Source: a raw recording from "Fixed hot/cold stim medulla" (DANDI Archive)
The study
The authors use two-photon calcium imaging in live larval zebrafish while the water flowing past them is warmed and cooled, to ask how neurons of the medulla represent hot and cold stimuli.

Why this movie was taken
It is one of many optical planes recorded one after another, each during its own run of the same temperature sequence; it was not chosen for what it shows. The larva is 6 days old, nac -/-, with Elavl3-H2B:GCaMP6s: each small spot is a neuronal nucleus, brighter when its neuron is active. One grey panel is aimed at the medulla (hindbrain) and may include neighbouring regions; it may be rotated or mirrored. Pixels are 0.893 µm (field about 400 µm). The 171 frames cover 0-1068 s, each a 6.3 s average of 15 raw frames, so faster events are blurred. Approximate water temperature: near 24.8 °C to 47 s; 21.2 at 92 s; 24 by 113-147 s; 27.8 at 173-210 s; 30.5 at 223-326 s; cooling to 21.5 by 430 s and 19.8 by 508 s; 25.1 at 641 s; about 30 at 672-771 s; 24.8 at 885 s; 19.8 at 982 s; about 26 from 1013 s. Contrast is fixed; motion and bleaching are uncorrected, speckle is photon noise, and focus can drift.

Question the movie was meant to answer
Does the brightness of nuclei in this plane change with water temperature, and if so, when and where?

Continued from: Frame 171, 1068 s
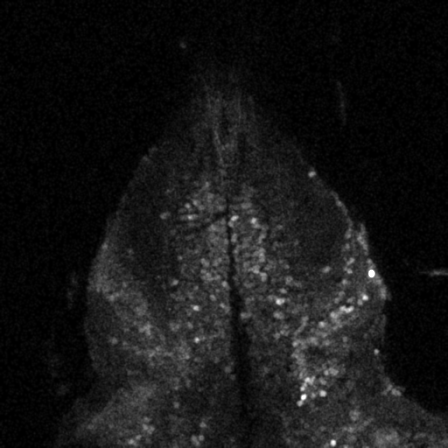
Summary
Medullary neurons receive thermal signals from sensory neurons and help set swimming. H2B-GCaMP6s reports their firing as slow nuclear calcium changes. Here many neurons, mostly in the medial columns, repeatedly fired together and fell quiet within seconds to tens of seconds. Activity built up during the first cooling and peaked as it reversed (101 s). It rose again after cooling began from both hot plateaus (352-402 and 829-854 s), and late in the last cooling (967 s). The second burst faded as the water levelled off near 25 °C, and activity rebuilt when cooling resumed. Fast warming was accompanied by short bursts at 672-678 and 1005-1011 s; the first warming to 30.5 °C evoked no broad response. Bursts at 138-144 and 465-484 s came without a sharp transition and with smeared nuclei, so movement-related firing probably contributes there. After each warming the section also shifted, then returned, swapping the cells sampled. By 1068 s the columns were fairly quiet again.

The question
The movie answers partly. Nuclear brightness does change, and much of the change falls near temperature transitions. The best evidence is cooling onset: medial nuclei on both sides of the cleft, an isolated neuropil neuron and nuclei flanking the tapered end brightened in place from 352 and at 829 s. Fast warming gave weaker, briefer bursts in a shifted but internally stable section. Against steady heat coding, the columns did not brighten together on the first hot plateau and faded on the second (685-722 s). In the cold, the medial columns rose and fell in bouts and were declining at 515 s. Cells in the lateral band and wide end opposite the brighter side were about 60-75% brighter at 21 °C than at 30 °C, while the neuropil background changed only about 15%. They may follow cold, but section depth also varied with temperature. Bursts at 144 and 471 s show that a transition is not required. The repeated section shifts follow warming in other recordings of this larva and in another larva, so they are probably passive and do not mark struggles. With no swimming record, thermal and motor drive remain unseparated.

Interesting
1. One isolated neuropil neuron and the rows of nuclei flanking the tapered end were active together at 101, 371-396 and 967 s, and weakly at 829 s for the rows. The neuron also flickered alone on the hot plateau. They may share an input, or the rows may include output cells toward the spinal cord. I am fairly confident that they are co-active, but not about their role. Motion-corrected imaging, tracing processes and single-cell ablation would test this.

2. The bursts at 144 and 465-484 s left out that neuron and those rows, although both were in the section. Two ensembles may therefore exist, one engaged near thermal transitions and one around movement. Confidence is moderate, because only two such bursts occurred. Faster imaging with tail recording, then fictive motor recording in paralysed fish, would separate them.

3. The lateral band and wide-end cells opposite the brighter side rose in each cooling and were slower to rise and fall than the medial bursts. They may carry a cold-related signal. Confidence is low, especially for the band, because comparing frames of similar depth removed its difference; the wide-end cells kept about a 30% rise. Volumetric imaging and regression against temperature, depth and movement could test this.

